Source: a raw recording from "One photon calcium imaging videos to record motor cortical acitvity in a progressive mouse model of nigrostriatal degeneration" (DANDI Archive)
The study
The authors image primary motor cortex (M1) repeatedly, at several ages, in MitoPark mice, which gradually lose nigrostriatal dopamine neurons, and in control mice, during a reach-to-grasp task. They ask how motor cortical activity and skilled movement relate to declining striatal dopamine.

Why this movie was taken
It is one recording of many, not chosen for its content, and may be uneventful. It shows control (non-parkinsonian) mouse ncb1796 at the 20-week age point, freely moving; no reach times are given. Excitatory M1 neurons, listed as layer 5 intratelencephalic (IT) cells, express viral CaMKII-GCaMP6f (brighter as calcium rises when a neuron fires). They are seen from the side through a prism GRIN lens with a head-mounted one-photon microscope at 20 Hz. Left: fluorescence at fixed contrast, with out-of-focus glow; any blood vessels look dark. Right: same field, local dF/F with field-wide changes removed, zeroed at each pixel's 25th percentile, -0.4% (black) to +5.1% (white); active neurons flash as bright spots, but vessel edges can also show with motion or width changes. The excerpt is 171 frames, 0 to 59.45 s, 7 raw frames averaged per frame (about 0.35 s), so faster events are blurred. No motion or bleaching correction was applied here. Scale not recorded; the view may be rotated or mirrored.

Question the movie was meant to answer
Which places in the M1 field change in calcium signal during the session, when, and do they change together or separately?

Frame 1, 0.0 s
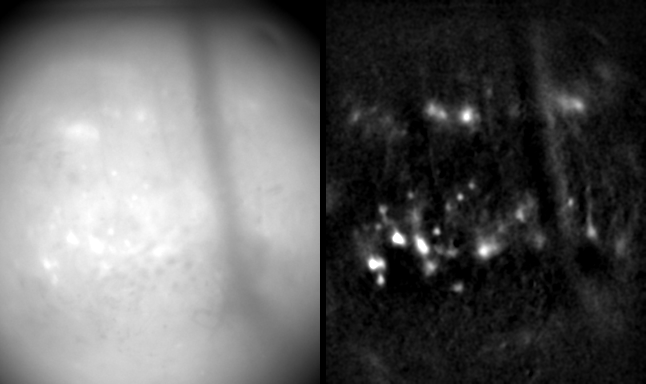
The excitatory neurons of motor cortex are already active in several places as the excerpt opens, within a field that the prism views from the side. These cells are listed as layer 5 IT neurons, which in other work project within cortex and to the striatum on both sides and receive dopamine-influenced input through basal ganglia loops. When one fires, calcium enters through voltage-gated channels and GCaMP6f brightens, decaying over hundreds of milliseconds, so each spot reports recent spiking rather than single spikes.

The strongest signals come from a band of compact, probably somatic spots, with at least five well above their own low baseline while others nearby are weak or silent. Beside the large vessel, one spot carries a thin process, plausibly a soma with its apical dendrite; if so, the pia lies on the side where a separate, more diffuse active row appears. That row could be dendrites or more superficial labelled cells. The vessel, dark because blood absorbs light, has a faint dF/F edge better explained by motion or width change than by firing.

Several sites are therefore elevated together, but one frame cannot show whether they rose together. The coming minute tests that in a control animal, with behaviour unknown.

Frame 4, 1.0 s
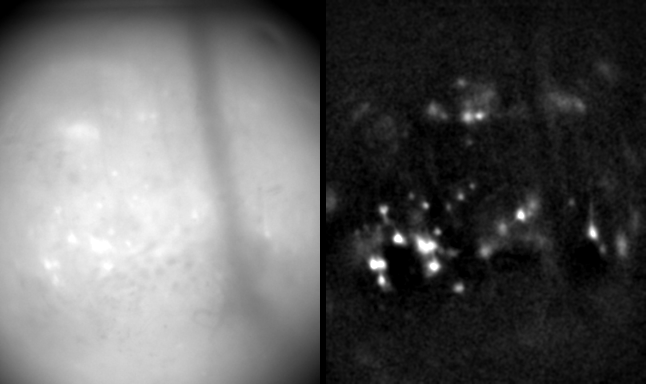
The motor cortex neurons are changing separately: within one second some calcium signals rise while neighbours fall. In the deep band, the bright cell near the middle fades steadily, as expected if its spiking has slowed and calcium is being pumped out. Meanwhile the neuron between it and the large vessel brightens, and two adjoining cells in the most active cluster climb, one by 0.3 s and its neighbour by 0.7 s. The cell across the vessel also brightens together with its thin process, strengthening the soma-and-apical-dendrite reading. In the more superficial row, one spot dims as its immediate neighbour appears, and a diffuse glow spreads above them, perhaps from dendrites or out-of-focus cells.

These staggered changes suggest different inputs or firing histories, although several cells stay high throughout. The vessel edge strengthens, then almost vanishes along its length by 1.0 s, favouring a small tissue shift over firing. Dark patches beside active cells probably reflect local background subtraction, so they are not evidence of inhibition.

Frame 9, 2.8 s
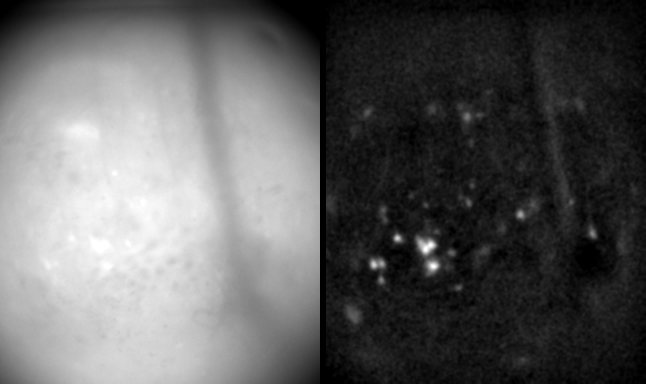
Much of the active population is now quieting: the calcium signal falls over one to two seconds in both the deep band and the more superficial row. This is slow for GCaMP6f after a single spike, so firing probably tapers rather than stopping abruptly, while pumps and exchangers clear calcium. The cell across the vessel dims along with its thin process, so the two have now risen and fallen together, as expected for one neuron.

The decline is not uniform. The central cluster first strengthens until about 1.4 to 1.7 s, and remains the brightest site at 2.8 s. In the superficial row, a site at the far end peaks near 1.7 s, and a diffuse spot beyond the deep cluster appears then and peaks near 2.4 s, as most others fall. Shared loss of drive, perhaps at the end of a movement, could explain the common decline, but behaviour is unknown. The vessel edge returns, so tissue motion may contribute, though it would not easily explain these staggered peaks.

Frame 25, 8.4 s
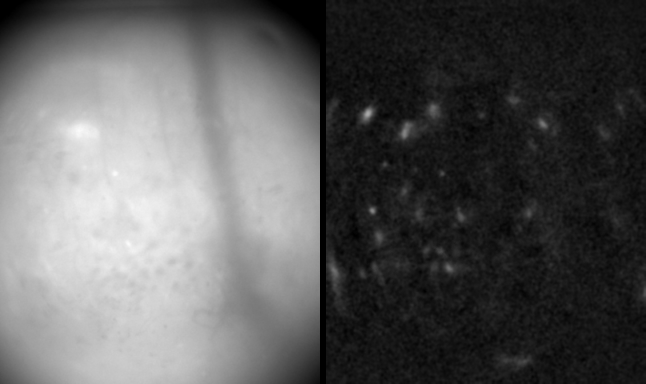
Activity is turning over rather than simply stopping: the deep cluster quiets over about four seconds while other neurons take brief turns. That decline far outlasts GCaMP6f decay, so firing probably dwindles. Meanwhile, a cell on the cluster's vessel side peaks near 4.5 s, and another at its deep edge, already brighter at 3.1 s, peaks at 5.2 s and lingers weakly to 8.4 s. The leftmost deep group and the cell across the vessel fade almost to baseline.

The superficial row follows its own schedule. Three compact sites reach their peaks together between 4.5 and 4.9 s and then fade separately: the one beside the vessel flares again by 7.7 s, and by 8.4 s the far-end neighbour, faint at 2.8 s, is stronger. These compact spots could be superficial somata or dendritic sites. Well below the deep band, a blurred source climbs slowly until about 5.6 s and ebbs over the next few seconds, probably an out-of-focus cell or group.

A faint line runs from the deep cluster toward the row at 3.5 s, while the tissue is still, plausibly an apical dendrite. This sequence weakens the earlier idea of a shared loss of drive and suggests shifting ensembles. The streak at the field margin appears by 5.2 s and persists to 8.4 s across small tissue shifts, so a process is likelier than motion.

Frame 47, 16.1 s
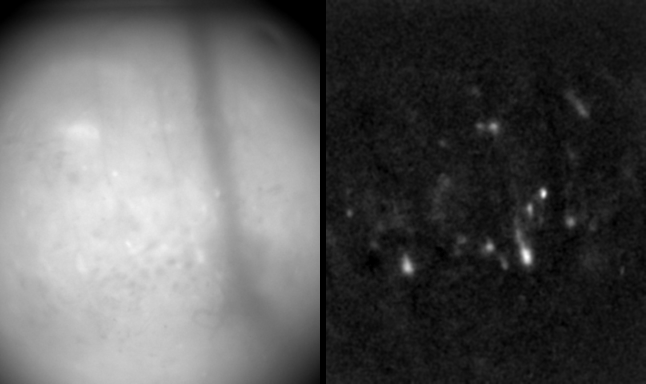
The motor cortex neurons first show a broad joint activation, then hand activity from cell to cell. At 9.8 s many superficial sites are raised together with a very bright deep neuron, a short row beside it, and a deep neuron near the field margin. Common input could explain this overlap. Most superficial sites fade by 12.2 s, while the brightest deep cell declines over about four seconds, suggesting continued firing.

Activity then shifts toward the vessel: two adjacent sites, one elongated, appear by 12.2 s and strengthen by 13.6 s, then a neighbour brightens through 16.1 s. This is not a simple travelling wave, because a distant deep cell rises alongside that last neuron.

That neuron and the earlier marginal one each show a process pointing toward the superficial row, supporting aligned apical dendrites. Yet deep cells are strong at 13.6 s while the row is nearly quiet, so the row is probably not just their dendrites, although dendritic calcium can differ from somatic. The compact spots beside the vessel at 16.1 s look more neuronal than edge motion.

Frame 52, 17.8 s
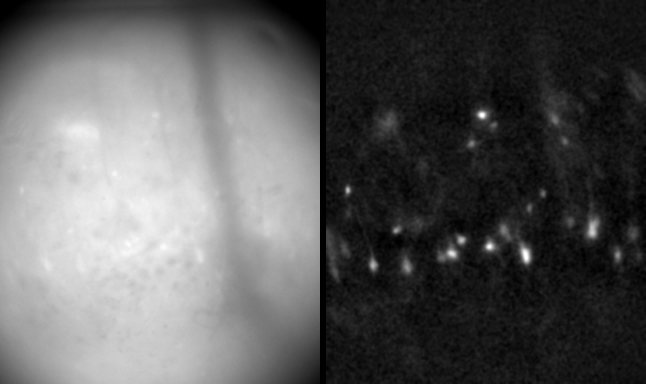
The deep neurons are recruited across nearly the whole width of the band, turning the earlier cell-to-cell handover into a broad but staggered activation. Two neurons beside each other in the central cluster light up in turn by 16.4 and 16.8 s. The cell across the vessel follows by 16.8 s and is brightest near 17.5 s, while neurons toward the opposite margin join between 16.8 and 17.5 s. Recruitment on both sides within about a second argues against a single travelling wave; shared input reaching cells with different thresholds or inputs is plausible, perhaps around a movement.

The activation is selective: the two compact sites beside the vessel fade, and the bright neuron near them peaks and then eases. Its process dims sooner than its presumed soma, as expected if a thin dendrite clears calcium faster. The far cell's long process toward the superficial row strengthens the apical-dendrite reading. In that row, one site dims as its neighbour rises. Faint curved streaks suggest some tissue motion, but it would not readily produce these separate somatic rises.

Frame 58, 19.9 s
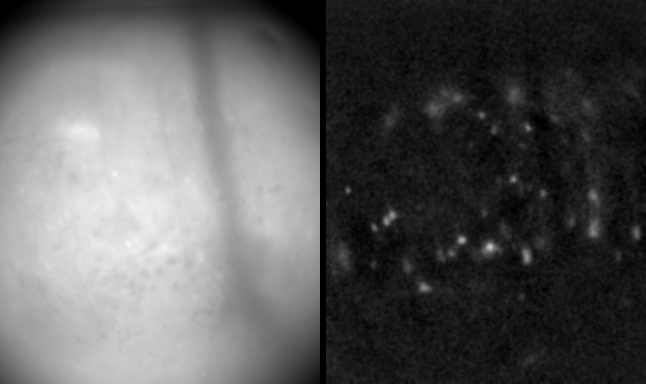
The broad activation of the deep band is winding down, but it breaks up cell by cell as new neurons take over. The central cluster peaks near 18.2 s, when one more neighbour joins, then fades over about a second. The bright neuron beside the vessel dims more gradually, suggesting that its firing tapers. The neuron between them weakens until 19.2 s, then partly rebounds by 19.9 s, a renewed rise that passive calcium clearance cannot explain and that probably reflects more spiking.

Other cells join late: a neuron toward the far margin strengthens by 18.9 s, and one below the band appears at 19.6 s. In the superficial row, activity shifts from the brightest site to two neighbours by 18.9 s; these then fade while the deep rebound begins, again suggesting partly independent activity.

At 19.9 s, diffuse superficial patches could be dendritic or out-of-focus calcium. The tissue is not displaced sideways at that moment, so lateral motion is an unlikely source, although the dark patches beside the vessel leave room for a small focus change.

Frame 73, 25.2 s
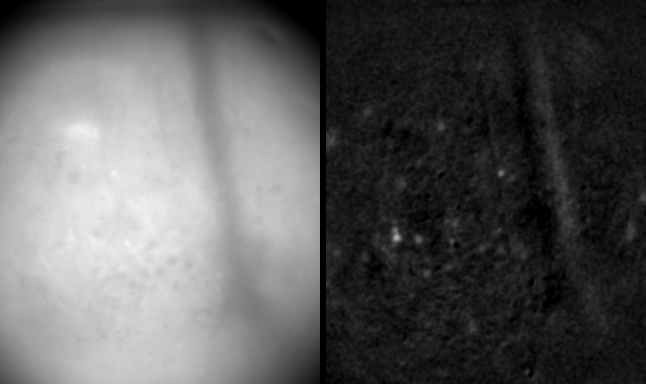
The motor cortex neurons move activity to intermediate depth while the deep band keeps quieting, then make one small late recruitment before nearly all fall silent. Compact sites between the deep band and the superficial row light in turn near the vessel, one peaking at 20.6 s and neighbours by 21.3 s, with sites across the vessel still active. The total active area halves between 19.9 and 21.7 s, so this is a change of members rather than a new burst. These may be intermediate-depth somata, though dendritic sites remain possible. The diffuse superficial patches fade as these sites brighten, so the two signals are separable.

The deep neurons then turn over individually: the bright central cell fades steadily, while its immediate neighbour, weaker until then, takes over by 22.0 s and peaks at 22.7 s. Three other sites peak with it: a new deep cell, one above the central cluster that lingers weakly to 24.5 s, and a superficial site. This brief overlap fits shared input to a small group. By 24.5 s the band is almost silent, suggesting reduced firing, with the cause unknown.

A neuron in the leftmost deep group starts to rise by 24.8 s, before paired vessel edges and an embossed texture at 25.2 s mark tissue displacement, so its activity is probably real.

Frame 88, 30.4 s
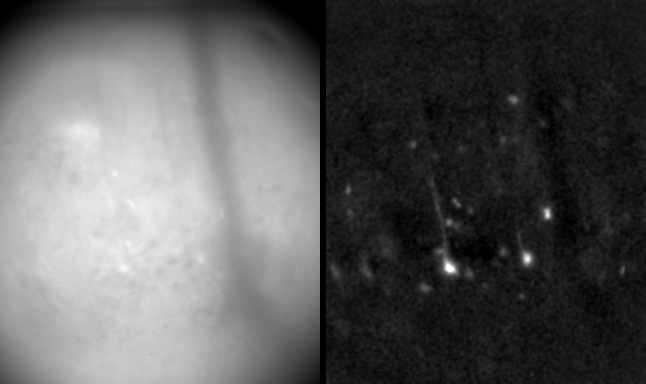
The motor cortex neurons build another broad activation over about two seconds, then narrow to a few strongly active cells. Single cells come first: one deep neuron between the central cluster and the vessel flares with a thin process at 25.9 to 26.6 s, as one leftmost deep neuron stays bright and then fades. A central-cluster neuron brightens by 26.9 s, and a chain of cells at the far margin of the deep band lights within about a second around 27.3 s. More deep cells and a group of intermediate-depth sites join by 28.0 s, and two compact superficial sites stand out at 28.7 s as deep recruitment broadens. Shared input could explain this overlap, but the staggered joining suggests that cells differ in threshold or input. A site at the vessel margin peaks only around 29.4 s.

By 30.4 s most sites have faded, while the central neuron and a deep neuron nearer the vessel brighten again after easing, which implies renewed spiking. Each now shows a process pointing toward the superficial row, the central one long and distinct. This strongly supports apical dendrites; their calcium may come from backpropagating spikes or local dendritic events.

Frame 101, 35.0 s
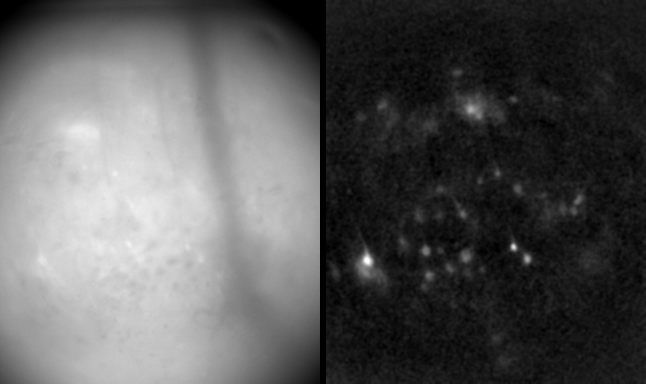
The motor cortex neurons pass activity along a small deep group, then recruit a wider population again. As the central neuron's long process fades by 31.1 s, its soma stays bright and a neighbour lights up beside it, followed weakly by a third. The faster loss of process signal again fits quicker calcium clearance in a thin dendrite, although less dendritic spiking could also explain it. The neuron near the vessel stays strong until 31.8 s, then declines over about three seconds, suggesting tapering firing. An adjacent site, offset from its process and so probably another cell, appears by 32.9 s and outshines it by 35.0 s.

In the leftmost deep group, a diffuse glow precedes a neuron that brightens sharply with its process by 34.3 s. The glow then shrinks as the soma strengthens, so it probably includes out-of-focus cells or neuropil. By 35.0 s many intermediate-depth sites, others across the vessel and a broad superficial patch have joined. Common input is plausible, but the superficial signal's cellular source remains unclear.

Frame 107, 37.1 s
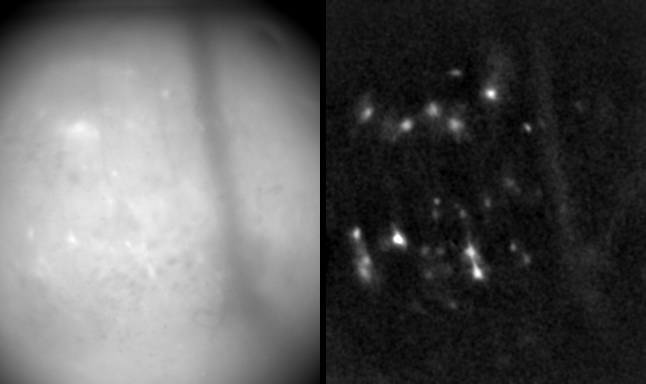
The motor cortex neurons enlarge the broad activation while replacing most of its members: the active area nearly doubles between 35.0 and 37.1 s as a few deep cells become very bright and superficial sites switch on. As the leftmost neuron fades, a compact site along its process rises by 35.7 s and outshines it by 36.0 s, so this is more likely a second soma than dendritic calcium. Its neighbour, with a short process, brightens from 35.7 s through 37.1 s, suggesting sustained firing. In the central cluster, another neuron emerges around 36.4 s, followed by an aligned site above it. That site could be another soma or the neuron's proximal apical dendrite.

Meanwhile the pair near the vessel and most sites across it decline. The broad superficial patch breaks into a mottled group by 35.7 s, so it probably combined several sources. Compact sites then brighten in turn beside it, until about six are active by 37.1 s alongside the deep rises, which allows for shared input but not lockstep firing. The faint vessel signal at 37.1 s probably reflects motion or width change.

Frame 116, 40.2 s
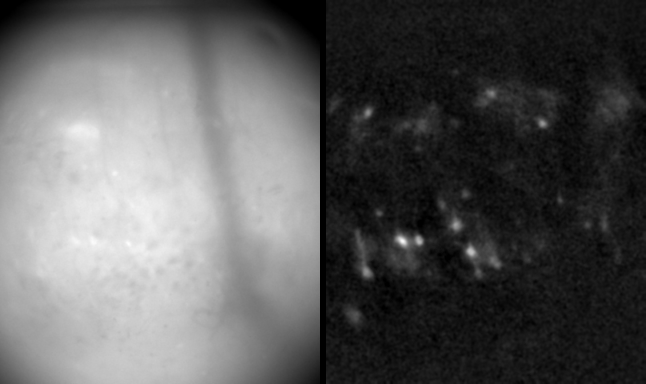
The motor cortex neurons quiet together over about two seconds, then begin another recruitment with a partly different set of cells. Most superficial and deep sites fade from 37.1 to 39.2 s, slowly enough to suggest tapering firing, but the far-end superficial site peaks against that trend near 38.1 to 38.5 s, and one just below the row appears at 38.8 s. The vessel signal and embossed texture at 38.5 to 39.2 s point to tissue displacement, so small changes then are uncertain. Movement of the animal is one possible cause.

After the texture clears, an intermediate-depth neuron above the central cluster rises by 39.9 s. By 40.2 s two cells light up beside the leftmost group, the nearer one right next to the neuron that was so bright at 37.1 s. That earlier neuron keeps fading as its neighbour climbs, so firing has passed between adjoining cells rather than resuming in one. In the central pair, the upper site now outshines the lower, reversing their order at 37.1 s, so it is more likely a second soma than the lower cell's proximal dendrite. Diffuse superficial signal also returns on both sides of the vessel, perhaps from dendrites or out-of-focus cells, consistent with shared input.

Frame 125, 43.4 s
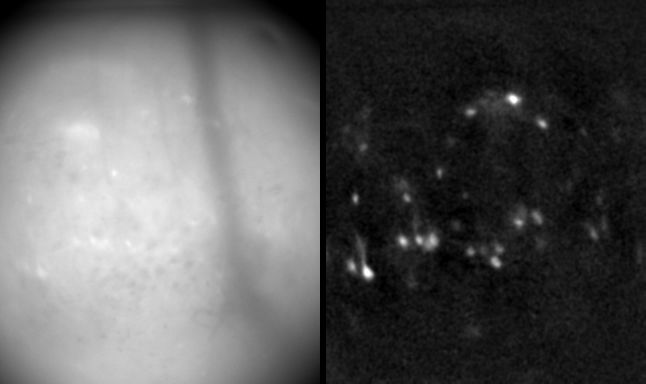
The motor cortex neurons complete the new recruitment by about 41.3 to 41.6 s, the broadest activation since the opening second, then pass activity between neighbours rather than quieting together. In the deep group beside the leftmost neuron, two cells fire strongly first. A third joins by 42.0 s and outshines them by 42.7 s as they ease. At 40.6 s the second cell shows a thin process toward the superficial row, probably its apical dendrite. The central cluster peaks near 41.3 s, as does the cell across the vessel, and both then taper, while a glow near the vessel gives way to two compact cells.

The leftmost neuron fires in two bouts. Its process is about half as bright as its soma through the first, which peaks near 42.0 s; the soma then dims to 43.0 s and surges again by 43.4 s, as a neighbour appears, but the process does not rise a second time. Spikes may have invaded the dendrite less well, as in visual cortex, where many layer 5 somatic events attenuate along the apical dendrite (PMC6974354), or the process may belong to another cell.

Superficial diffuse signal fades by 42.7 s, but one compact site hands over to another that peaks at 43.4 s, so the two signals are separable. Faint embossing near 42 s suggests slight motion, too weak to explain these rises.

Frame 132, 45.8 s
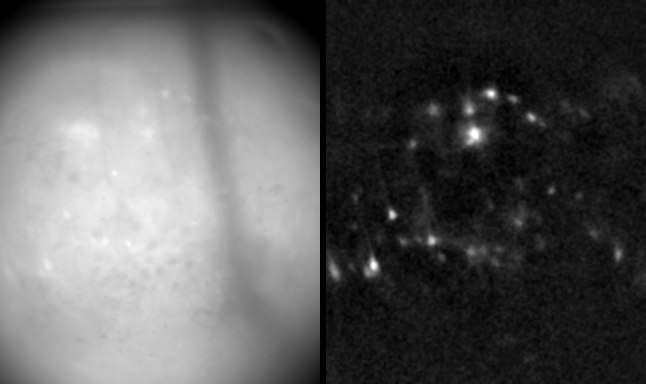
The motor cortex neurons quiet together, then activate a partly different ensemble. From 43.4 to 44.8 s most deep and superficial calcium signals fall, as expected if firing slows widely. The leftmost neuron again loses its process signal before its soma.

By 45.1 s a second soma appears beside it and outshines it by 45.5 s, with its own thin process by 45.8 s. Both cells are visible together and nearby cells stay in place, so displacement does not explain this handover. An intermediate-depth neuron, silent before, joins at 45.5 s and strengthens, as does one beyond the vessel.

The strongest recruit lies just below the superficial row: faint at 45.1 s, it becomes intense by 45.8 s, so it probably fires a sustained burst. Its large, compact core with a scattered-light halo favours a superficial soma over a dendrite. Meanwhile, the row's peak passes to a neighbour. The faint band linking deep cells at 45.8 s could be neuropil, out-of-focus cells or slight motion.

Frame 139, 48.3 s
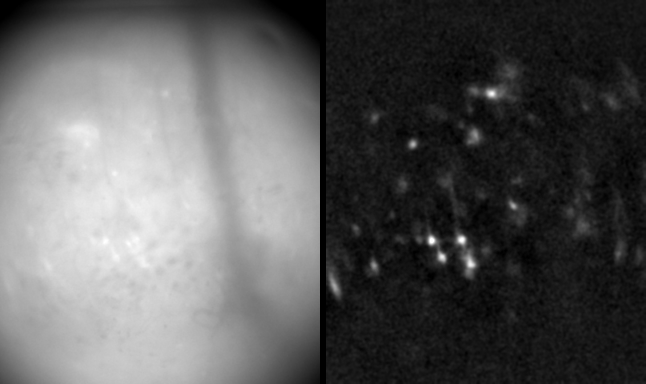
The motor cortex neurons shift their strongest activity from the superficial burst to a deep central ensemble. The superficial neuron stays intense until about 46.5 s, then fades over a second or more, so its firing probably tapers. Meanwhile, much of the faint deep band seen at 45.8 s resolves into separate compact sites by 46.5 s, which favours individual neurons over motion.

The central neuron and its process are strong through 46.9 s. It dims at 47.6 s, then rebounds by 47.9 s, implying renewed spiking. A neighbour toward the vessel and deeper cells join it, and by 48.3 s that neighbour has its own long process, while the leftmost neurons have weakened. Shared local input or recurrent excitation could produce this clustering.

At 46.9 s the central process points toward a brightening compact site just below the superficial row. That site stays bright as soma and process dim, so it is probably another cell, although local dendritic calcium is possible. Streaks across the vessel may include tissue motion.

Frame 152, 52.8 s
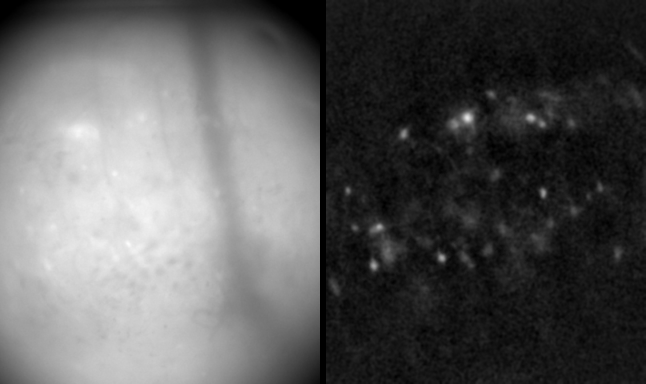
The motor cortex neurons let the deep central ensemble run down over about three seconds, then recruit a largely different population within about 0.7 s. The ensemble does not decline in unison: one deeper cell becomes the strongest at 49.0 s as its upper neighbour eases, and by 49.7 s several adjoining sites toward the vessel are lit together. The long process has nearly gone by 49.0 s while its soma is still bright, again losing its signal first. In the superficial row a neighbour joins at 49.7 s, then both taper.

At 50.4 to 50.7 s a deep cell beside the central neuron and an intermediate-depth site above it flare in step, joined by a stout process. The process fades within a fraction of a second while both ends decline more slowly. This could be a soma with dendritic calcium, or two aligned cells. Embossing from 50.0 s and a vessel band strongest at 51.1 s mark tissue displacement, but it is too small to create this flare.

By 52.8 s two superficial clusters, the leftmost deep group and scattered intermediate-depth cells are active together, while the central ensemble is mostly quiet apart from one deeper cell that had briefly rebounded. Persisting cells keep their positions and the vessel band is gone, which favours real firing. Shared input to a new ensemble is plausible; the diffuse glow around these sites may be out-of-focus cells or dendrites.

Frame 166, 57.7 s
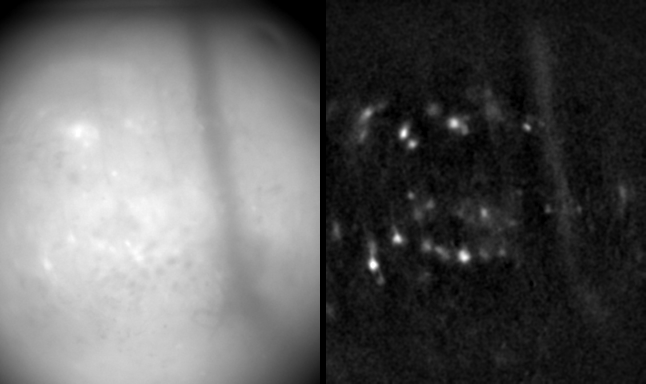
The motor cortex neurons shift activity between depths: the mixed ensemble peaks near 53.2 to 53.5 s and fades, a few deep cells take over, then superficial sites dominate before the deep band returns. At 54.9 to 55.3 s the central pair and a neuron nearer the vessel, with a long probable apical dendrite, stand out as most superficial sites weaken.

By 56.0 s superficial sites strengthen, and by 57.0 s several are intense while the deep band is nearly quiet. This again argues that the row is not simply dendrites of these deep cells. By 57.7 s the leftmost deep neuron, its neighbour (both with processes) and a central row are strongly active. Excitation from layer 2/3 to layer 5 is the strongest local pathway in mouse vibrissal motor cortex (PMC3014926), but synapses act within milliseconds, so a superficial lead of about a second is too long for a simple relay. A gradual build-up of drive during sustained superficial firing, or separate inputs with different timing, would fit better.

The vessel band, faint at 57.0 s and stronger at 57.7 s, suggests motion or width change. The elongated far-end superficial site brightens too; it was also active near 38.1 s with little displacement, so firing is likelier than motion, and displacement would not readily produce the compact deep rises.

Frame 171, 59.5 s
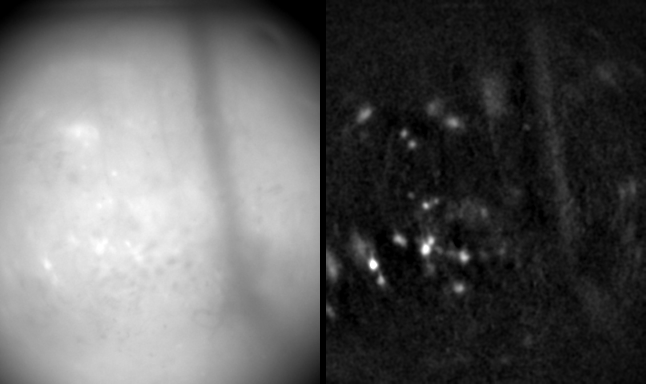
The motor cortex neurons finish the shift into the deep band: the leading superficial sites taper, two others peak only around 58.1 to 58.4 s before fading, and the central pair, weak at 58.1 s, flares together by 58.4 s and peaks near 58.8 s, probably as a burst. One or two thin processes run from the pair toward the superficial row, then fade by 59.5 s while the somata stay bright, the same order seen in earlier apical dendrites. Intermediate-depth sites beside them persist as the processes fade, so they are probably separate cells.

Recruitment remains staggered. The neurons on either side of the pair peak around 58.1 to 58.4 s, the leftmost neuron's deeper neighbour strengthens from 58.1 to 58.8 s, and a cell below the band appears at 59.1 s. The vessel band is strongest at 58.8 s, so faint marginal streaks are uncertain.

Over the minute, calcium signals overlap in broad activations, yet individual cells rise and fall separately, consistent with shared input to shifting ensembles. Any link to reaching remains untested here.

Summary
Excitatory neurons in motor cortex fire in changing groups. Spiking admits calcium, GCaMP6f brightens, and calcium clearance dims it again. Through the prism, a deep band of somata, some with processes toward a more superficial row, tends to rise with that row (correlation about 0.4 over the minute), though either can lead. Sites between them follow a schedule largely independent of the row.

Deep and superficial sites began active and mostly quieted by 7 s. Broad but staggered activations followed near 9.8, 17.5, 28.7, 37, 41.6, 46, 53 and 58.8 s, with near-silence around 12, 24.5, 39.5 and 51.8 s. Between them, activity narrowed to a few cells or passed between neighbours, at times between adjoining somata, as at 22 and 40 s. Near 16 s it centred beside the vessel. From 45.1 to 46.5 s a strong superficial source flared, then a deep central ensemble dominated until about 49 s. At 57.0 s superficial sites led while the deep band was nearly quiet; the deep band then returned and stayed active to 59.5 s. Declines over seconds suggest tapering firing, and rebounds suggest renewed spiking. Shared input to cells with different thresholds or inputs is plausible, but behaviour is unknown.

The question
Partly answered. Signals change at deep somata, intermediate-depth sites, the superficial row and cells across the vessel, both together and separately. The number of sites active at once varies about twice as much as independent timing would give, even after the opening seconds, so they are partly coordinated; recruitment within each activation is still staggered. Separation is clear at 16.1 s (a few deep cells beside the vessel), 21 s (intermediate sites while the deep band quiets), 45.8 s (a superficial flare) and 57.0 s (superficial without deep). Vessel signal and embossing at 0 to 0.7, 11.5, 25.2, 38.5 to 39.2, 51.1 and 57.7 to 59.5 s coincide with tissue displacements far smaller than a soma. The movie cannot link activity to reaching. Subtraction of field-wide changes may also hide fully shared signals, the brightest cells exceed the display range, and overlapping cells were not fully separated.

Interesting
1. The opening and closing ensembles partly match: at 1.7 and 59.1 s seven of about fifteen active sites are shared, where about two would be expected by chance, including leftmost neurons and a central cell. Displacement alone does not explain it, because the tissue was in its resting position at 1.7 s. A repeated movement or brain state could reactivate part of one ensemble. Low confidence, since shuffled timings sometimes give a best match as good. Test: motion-correct, extract cells, look for repeats over the whole session and align to video.

2. Processes dim before their somata (17.8, 31.1, 49.0, 59.5 s). By 17.8 s one process had fallen to about an eighth of its peak while its soma kept over half. Slower somatic than dendritic kinetics are known in layer 5 of visual cortex (PMC6974354). At 43.4 s one soma surged again without its process, so dendritic spiking may also fail or end sooner. Good confidence in the order, moderate in the cause. Test: two-photon imaging of soma and dendrite in sparsely labelled cells.

3. Superficial sites can be active without the deep band (57.0 s), and one compact source was intense at 45.8 s. Some may be superficial somata outside layer 5. Moderate confidence; independent dendritic events remain possible. Test: histology beneath the prism, or layer-restricted Cre-dependent GCaMP.

